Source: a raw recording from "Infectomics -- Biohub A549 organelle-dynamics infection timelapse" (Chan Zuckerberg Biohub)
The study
Live A549 human lung adenocarcinoma cells carrying a fluorescent organelle reporter are imaged over time on Mantis, a combined label-free and light-sheet microscope, with or without virus, to follow organelles during infection. With this marker, 8 uninfected and 8 dengue fields were filmed.

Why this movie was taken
It is one of the dengue fields (MOI 5), part of a systematic collection and not chosen for what it shows. Top panel: fluorescence, green = SEC61B (endoplasmic reticulum), magenta = mCherry viral infection sensor. From general knowledge, not the record, such sensors are anchored in the endoplasmic reticulum and are designed to enter the nucleus once cut by the viral protease. Bottom panel: label-free phase of the same field, one plane. 125 frames, 10 min apart, 4 to 24.67 h after infection (assuming the archive's time refers to the first frame); 0.189 µm per pixel. Fluorescence is a projection that may miss part of the cells' depth, shown at fixed contrast with gamma 0.7; bright parts can saturate. Bleaching, drift and focus are uncorrected. Other fields of this well may show the same cells.

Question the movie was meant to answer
Do the endoplasmic reticulum, the sensor's location and the cells' shape change after dengue virus is added, and if so when and in which cells?

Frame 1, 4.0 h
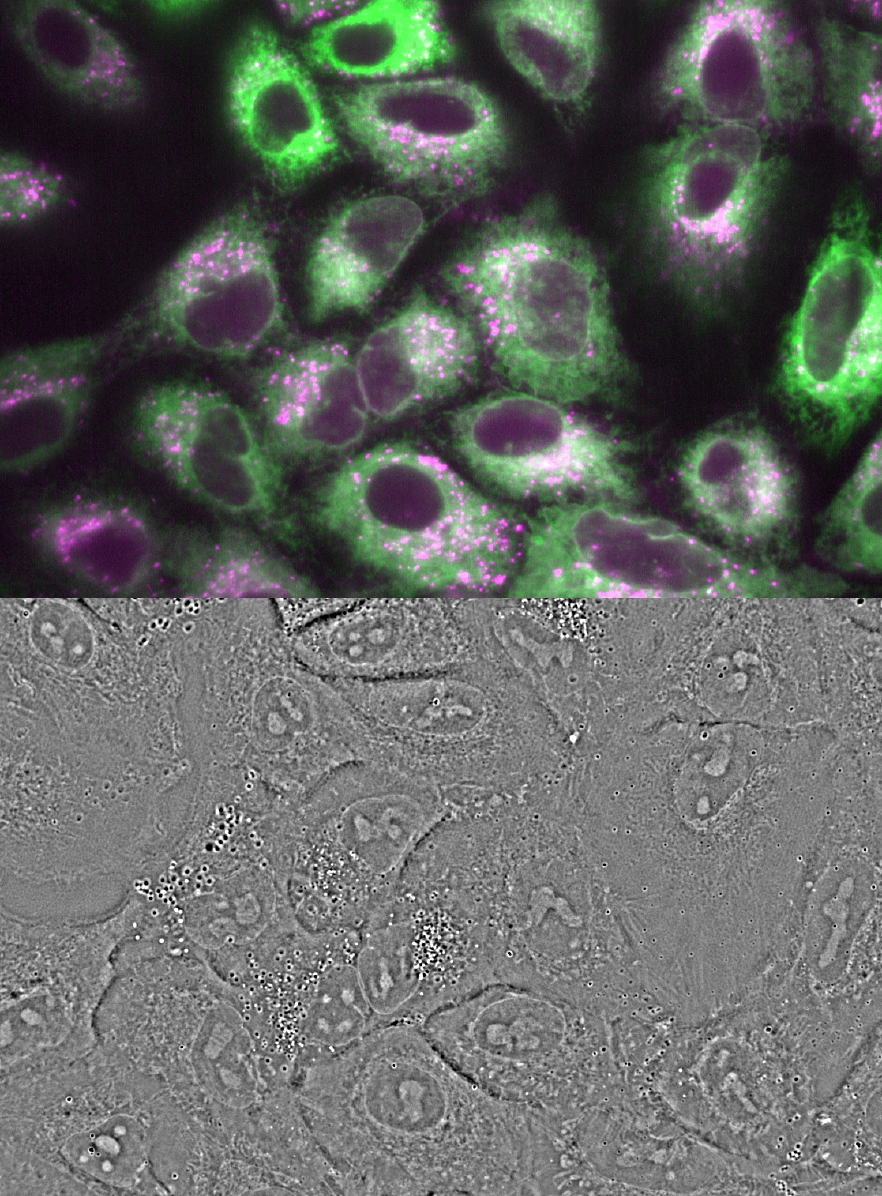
These A549 cells are a flat epithelial layer, and their endoplasmic reticulum (ER) is both the organelle being followed and the membrane dengue needs. SEC61B, part of the translocon that passes new proteins into or across the ER membrane, marks a sheet continuous with the nuclear envelope and dense around the nucleus, loosening into a network toward the cell edge. In other work, dengue enters by endocytosis, its RNA is translated at the ER as one polyprotein, and the viral protease NS2B-NS3 helps cut it before replication vesicles bud into ER membrane. The sensor should report that protease by releasing mCherry into the nucleus.

At 4 h the cells look healthy and show no clear sign of infection. The ER is lacy with smooth nuclear rims, and phase shows spread cells with intact nuclei and prominent nucleoli. SEC61B level varies several-fold between cells, probably reflecting expression. The sensor sits mostly in bright perinuclear puncta, perhaps lysosomes where mCherry resists degradation, rather than in an even ER pattern. Nuclei already carry a weak sensor haze, which could be leak, basal cleavage or out-of-focus light, so infection must be judged by a rise above each cell's own baseline. Refractile granules clustered in some cells are probably lipid droplets or other vesicles.

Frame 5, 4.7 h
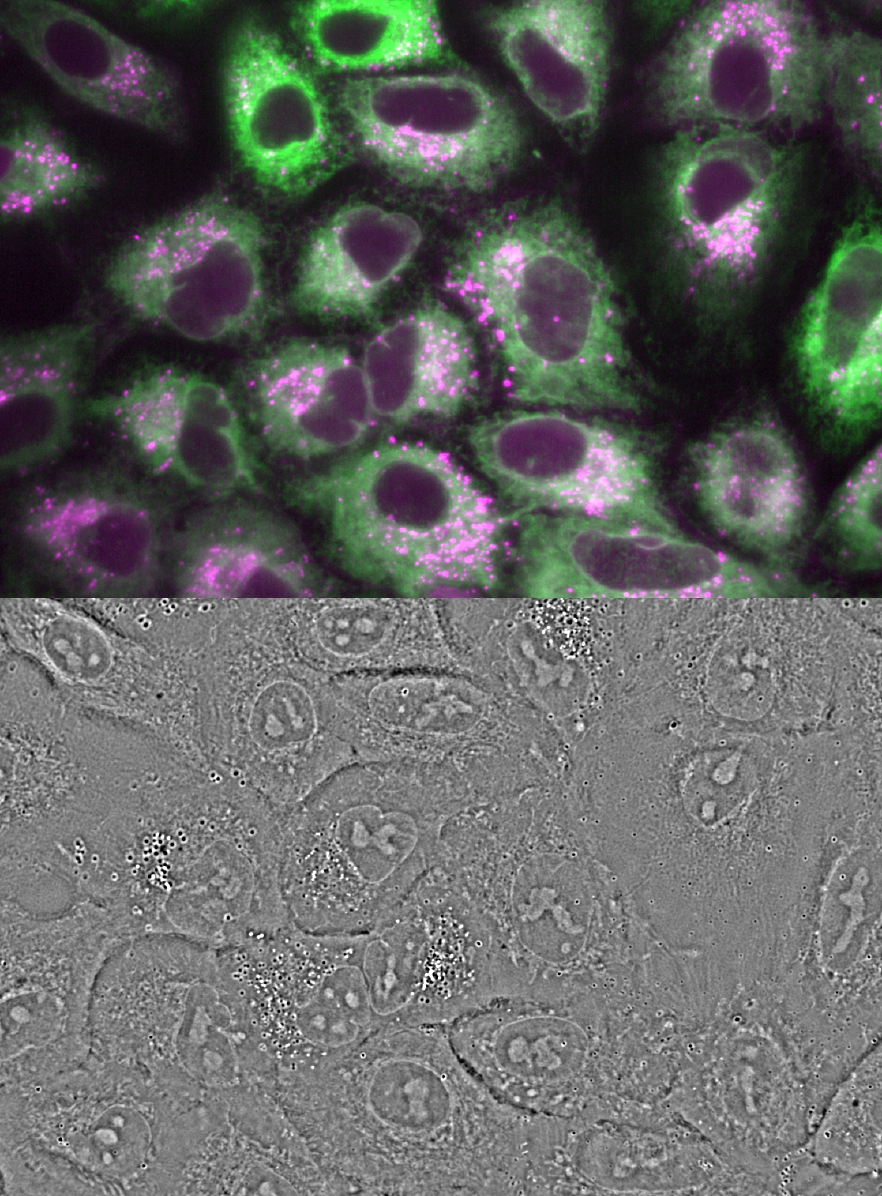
The cells are still doing ordinary housekeeping, moving organelles and shifting slightly within the layer, and no infection response is visible. Sensor puncta rearrange between successive frames, and in the cell beside the broad, thin spread area they gather into a compact cluster against one side of the nucleus. That suggests vesicles carried inward along microtubules toward the organizing centre, probably by dynein, and supports an endolysosomal identity for the puncta over fixed ER sites. Refractile granules in one cell on the other side of the layer likewise draw together from a scattered trail.

No nucleus shows a clear, sustained sensor rise above its own baseline. Some nuclei look more sensor-rich, as in the large central cell, but mainly because less SEC61B signal overlies them, which a small focus shift or ER movement could cause. Nuclei rotate and indent, one becoming heart-shaped, yet their envelopes and nucleoli stay intact. The ER remains a lacy network, so any early viral translation is still below what this sensor reveals.

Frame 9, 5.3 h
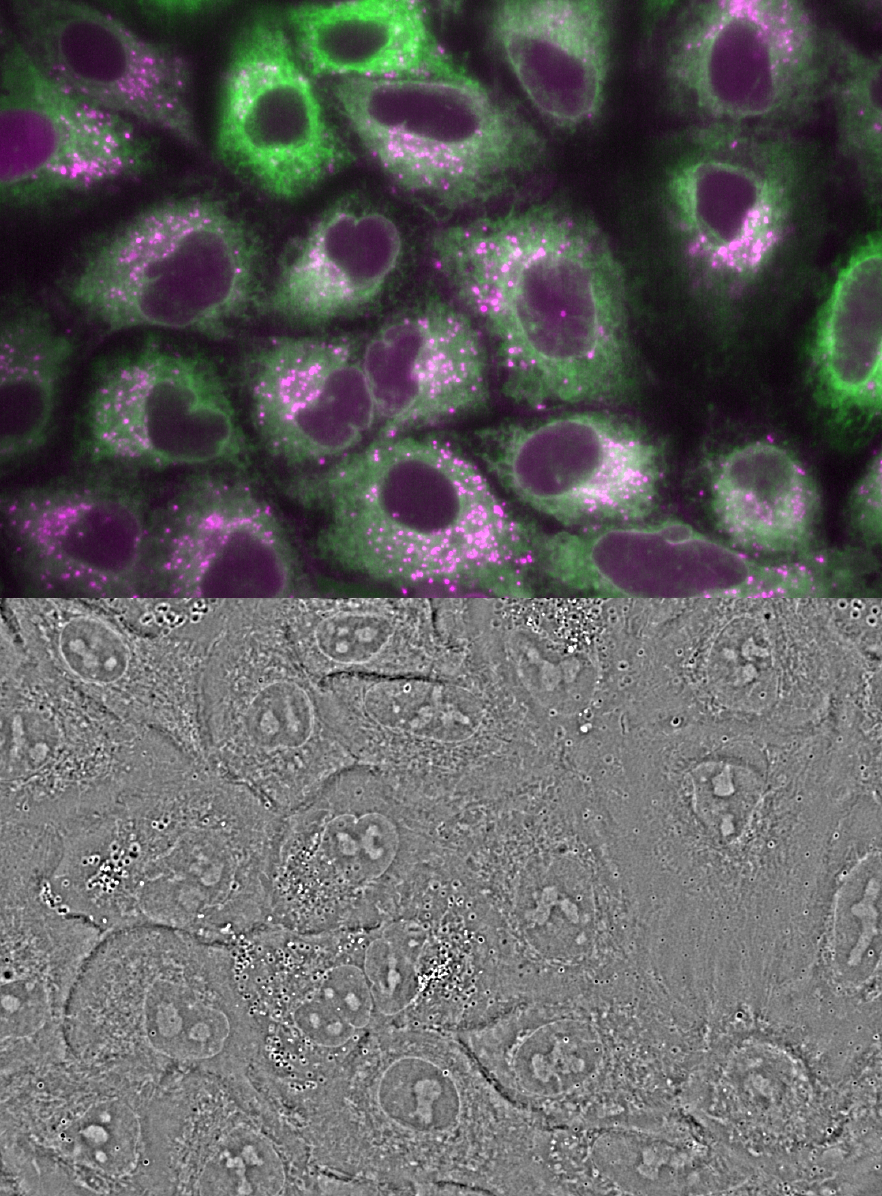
The layer is still remodelling mechanically, with no convincing sign that viral protease has acted. The clearest change is in the cell at the left of the layer with the pinched nucleus: over about 40 minutes its elongated nucleus shortens and broadens into a heart shape, with SEC61B-bearing ER filling the cleft. The envelope stays continuous and phase still shows distinct nucleoli, so this is folding, not breakdown. Shifting cytoskeletal forces on a soft nucleus probably cause it, and similar folds in neighbours argue against reading it as infection.

A cell entering at the left edge has the most sensor-rich nucleus in view. It was barely visible before, so it has no baseline: high expression is as plausible as early cleavage, and it deserves following. Elsewhere, nuclear sensor shows no sustained rise.

The refractile granules spread and regroup within this interval, so their earlier gathering looks like reversible trafficking rather than a lasting inward trend. The ER remains lacy, without new dense aggregates.

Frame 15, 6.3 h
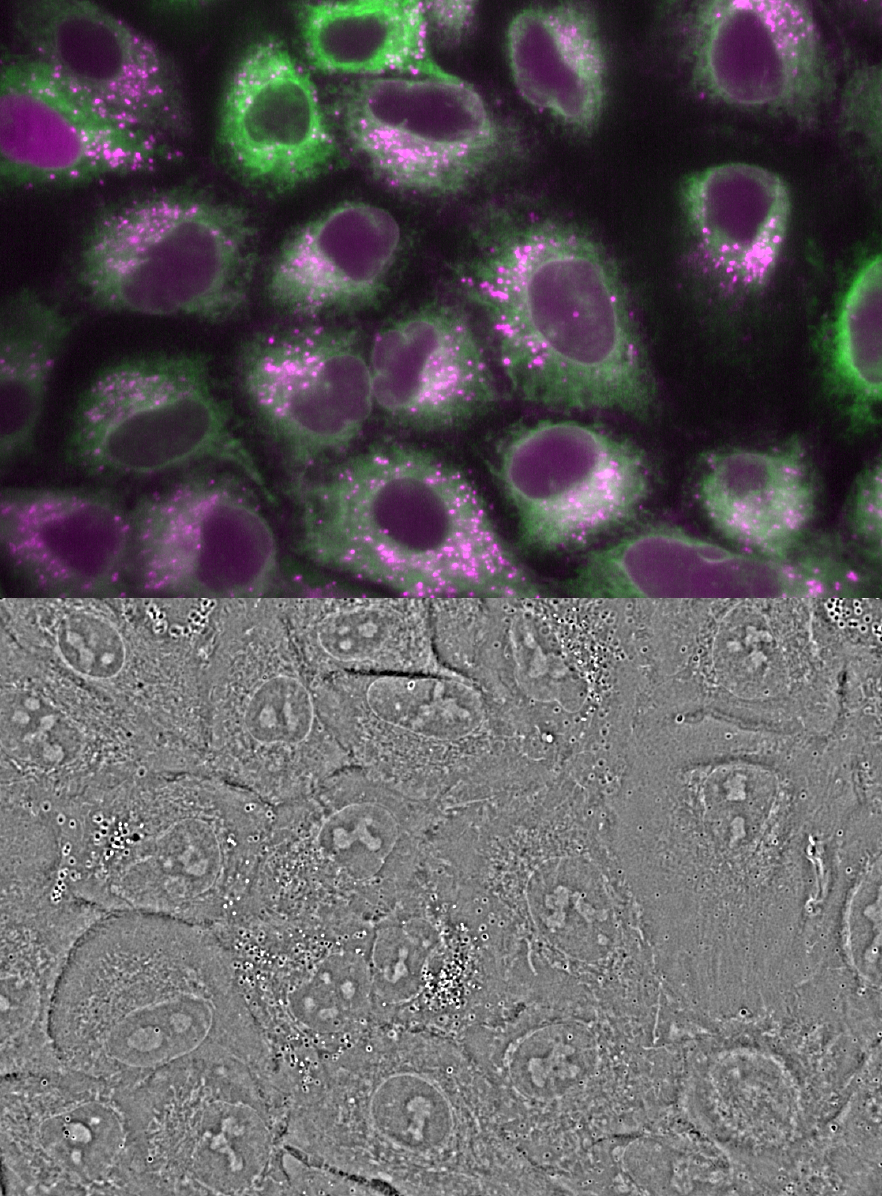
The folded nuclei are relaxing, which supports a reversible mechanical cause. The heart-shaped nucleus in the left-hand cell loses its cleft within about half an hour, then settles into a smooth, elongated oval. The notched nucleus in the smaller cell above and to its right also rounds out. Their envelopes and nucleoli persist, so cytoskeletal load on these nuclei has probably shifted.

The cell at the left edge is now the best candidate for early sensor cleavage: its already sensor-rich nucleus brightens gradually over the hour, while most neighbours stay near baseline. Viral protease releasing mCherry would fit, but its high expression and its movement into view or focus could contribute, so the rise must persist to count.

In the large central cell, sensor puncta collect along one side of the nucleus, consistent with microtubule-based vesicle transport. Peripheral ER fades around the cell in the broad, thin area, but phase shows it still spread, so a focus change is likelier than ER retraction.

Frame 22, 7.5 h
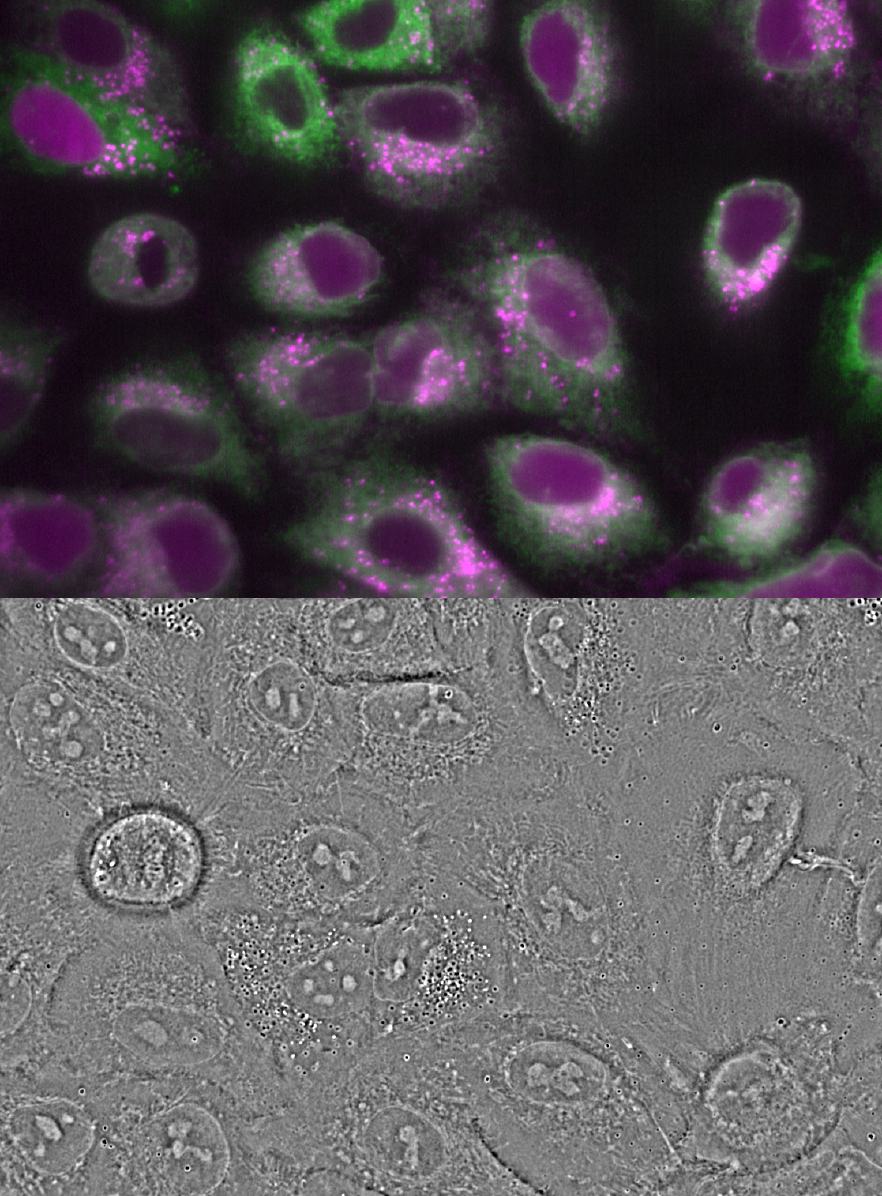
The left-hand cell with refractile granules at its margin is entering mitosis, a normal division step rather than evident viral damage. Its nucleus becomes notched beside the sensor puncta, its nucleoli fade from phase by about 7.2 h, and within the next 20 minutes the cell retracts and rounds up. The nuclear sensor signal collapses as the envelope opens, probably mixing mCherry into the cytoplasm. SEC61B then surrounds first an irregular dark area and finally a narrow bar, most likely chromosomes excluding ER as they gather into a plate. Smooth rounding without blebs argues against apoptosis. Actomyosin contraction and osmotic swelling typically drive such rounding.

Elsewhere the first sustained-looking sensor rises begin at about 6.7 to 7.0 h. By 7.5 h the large central, lower-centre and broad, thin cells and one near the top of the layer have gained roughly a quarter to a third over their own 6.3 h nuclear level. The bottom-centre, upper-centre and SEC61B-rich top-left nuclei stay flat, and uninfected fields, whose ER also dims, show no matching wave of nuclear brightening. Early cleavage by viral protease is therefore plausible, though the rise is still small. The left-edge nucleus, which rose earlier, has plateaued for now.

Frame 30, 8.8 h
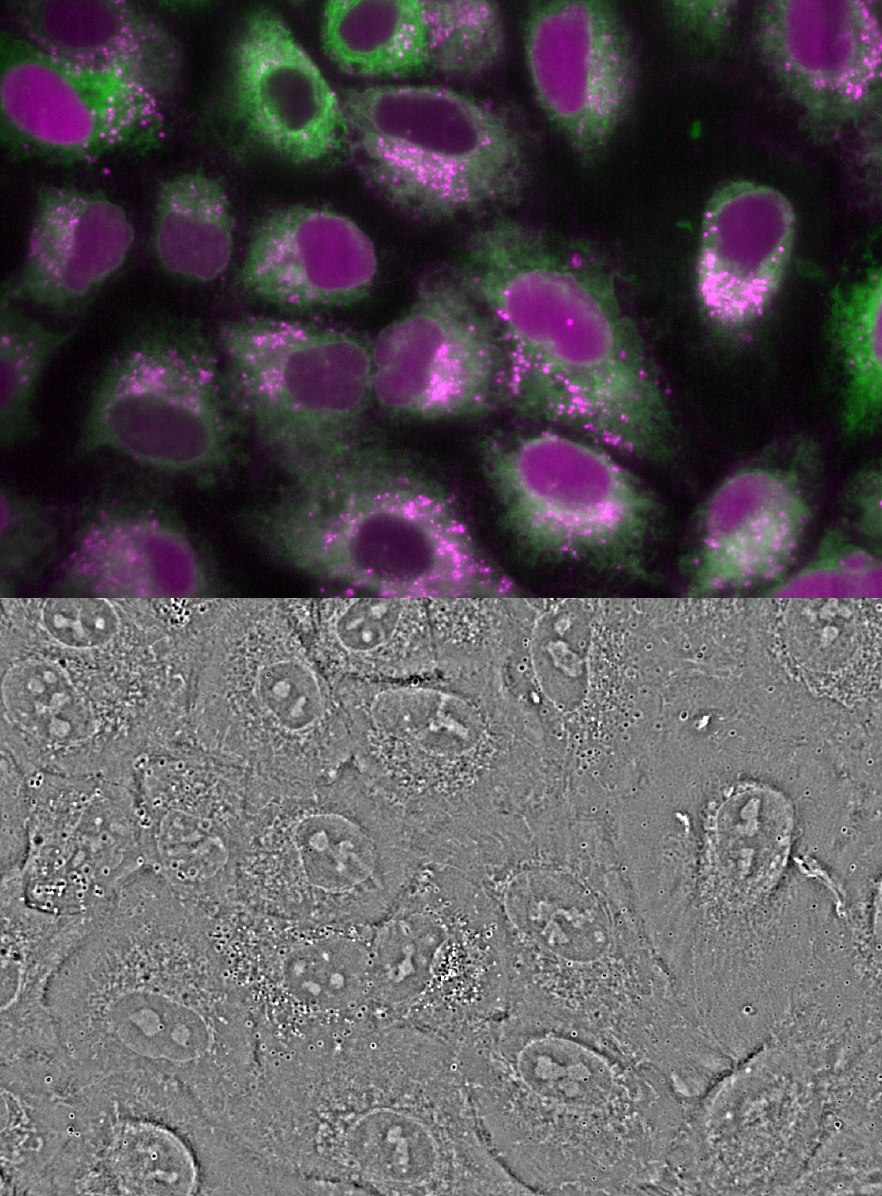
The dividing left-hand cell completes mitosis, confirming the earlier reading and arguing against infection damage. Within one 10-minute step its metaphase bar gives way to two rounded daughters joined by a narrow bridge, with SEC61B surrounding a dark slit of chromosomes in each. By 8.0 h the daughters are flattening and sensor is already filling their new nuclei. These nuclei then enlarge into smooth ovals with ER banked beside them, and nucleolar material returns in at least one.

That early refilling need not mean viral cleavage: daughter nuclei in an uninfected field also take up a little sensor as their envelopes reform, then darken over the next two to three hours. Here both daughters instead edge upward through 8.8 h, one of them to about half again its mother's level, so cleavage may be adding to the nuclear pool.

The large central and lower-centre nuclei keep gaining and now hold about one and a half times or more of their 6.3 h level. Several others, including the nucleus near the top of the layer and the oval nucleus beside the new daughters, rise too, and the left-edge nucleus resumes a small climb. Their ER shows no new dense aggregates, so any cleavage comes without visible ER remodelling.

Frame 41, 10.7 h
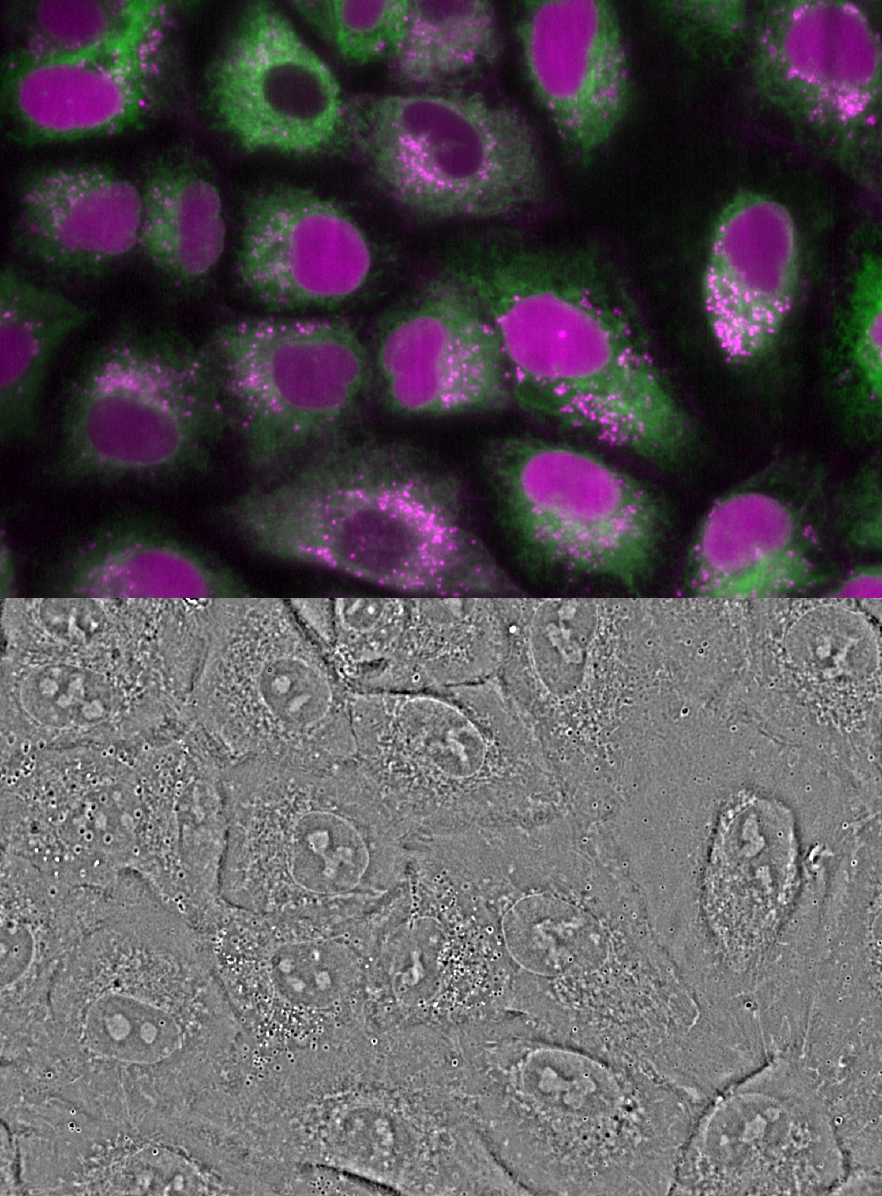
The viral protease is now probably active in most cells of this field. The large central cell's nucleus gains sensor steadily through the whole interval, and the lower-centre, lower-right, oval left-centre and granule-rich central cells each gain roughly 40 to 50 per cent as well. In the lower-centre and lower-right cells the perinuclear sensor haze thins, leaving ER that looks relatively richer in SEC61B. That is the redistribution expected if NS2B-NS3 cuts mCherry from its ER anchor and the nucleus imports it. Nuclei in uninfected fields stay dark at this time, which argues against drift in exposure, bleaching or ordinary sensor turnover as the cause.

Timing differs between neighbours. The left-edge nucleus, the earliest to rise, is still climbing slowly; the lower-left cell with two prominent nucleoli has only just started; the upper-centre and bottom-centre nuclei remain far dimmer, and the SEC61B-rich cell near the top left has not risen at all. Staggered viral entry or replication would give this spread, though sensor expression also varies between cells.

Candidate cells stay spread, with nucleoli and lacy ER intact, so any cleavage precedes visible damage. The upper-centre nucleus curls around clustered puncta with little sensor gain, again separating nuclear folding from the infection readout.

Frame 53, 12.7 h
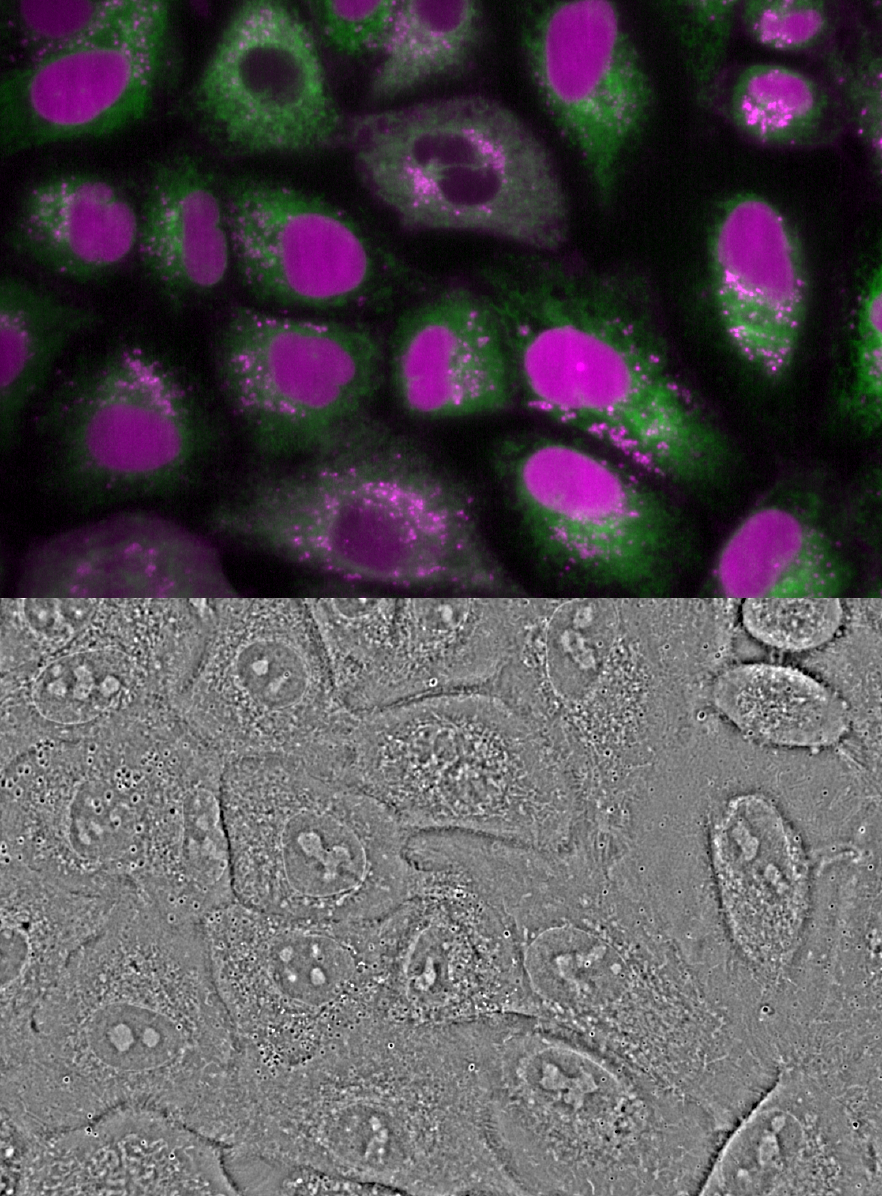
Nuclear sensor keeps rising across the layer while the cells go on dividing. The lower-left cell with two prominent nucleoli, already starting to rise at 10.7 h, gains well over half again in nuclear mCherry, and the narrow cell in the broad, thin area continues its climb as its puncta thin. Progressive cleavage by viral protease fits, and uninfected nuclei show no such gain. The SEC61B-rich cell near the top left stays dark, and the bottom-centre cell rises only a little.

The sensor-rich upper-right cell rounds by 12.0 h, pinches at 12.3 h and forms two daughters by 12.5 h, whose central sensor signal has returned by 12.7 h. If it is infected, infection has not stopped its division.

The upper-centre cell is probably in late prophase or just passing envelope breakdown: its nucleoli dissolve into granular, condensing chromatin, SEC61B-bearing membrane crosses the notched nucleus, and puncta gather at its opposite sides, perhaps around separated centrosomes. Its nucleus had begun to gain sensor by 12.2 h, before these changes, so cleavage may already have started. In the bottom-left cell, nuclear mCherry abruptly disperses as nucleoli disappear and the margin retracts, suggesting mitotic envelope breakdown rather than reversal of the infection signal. Non-dividing candidates retain intact nuclei and lacy ER.

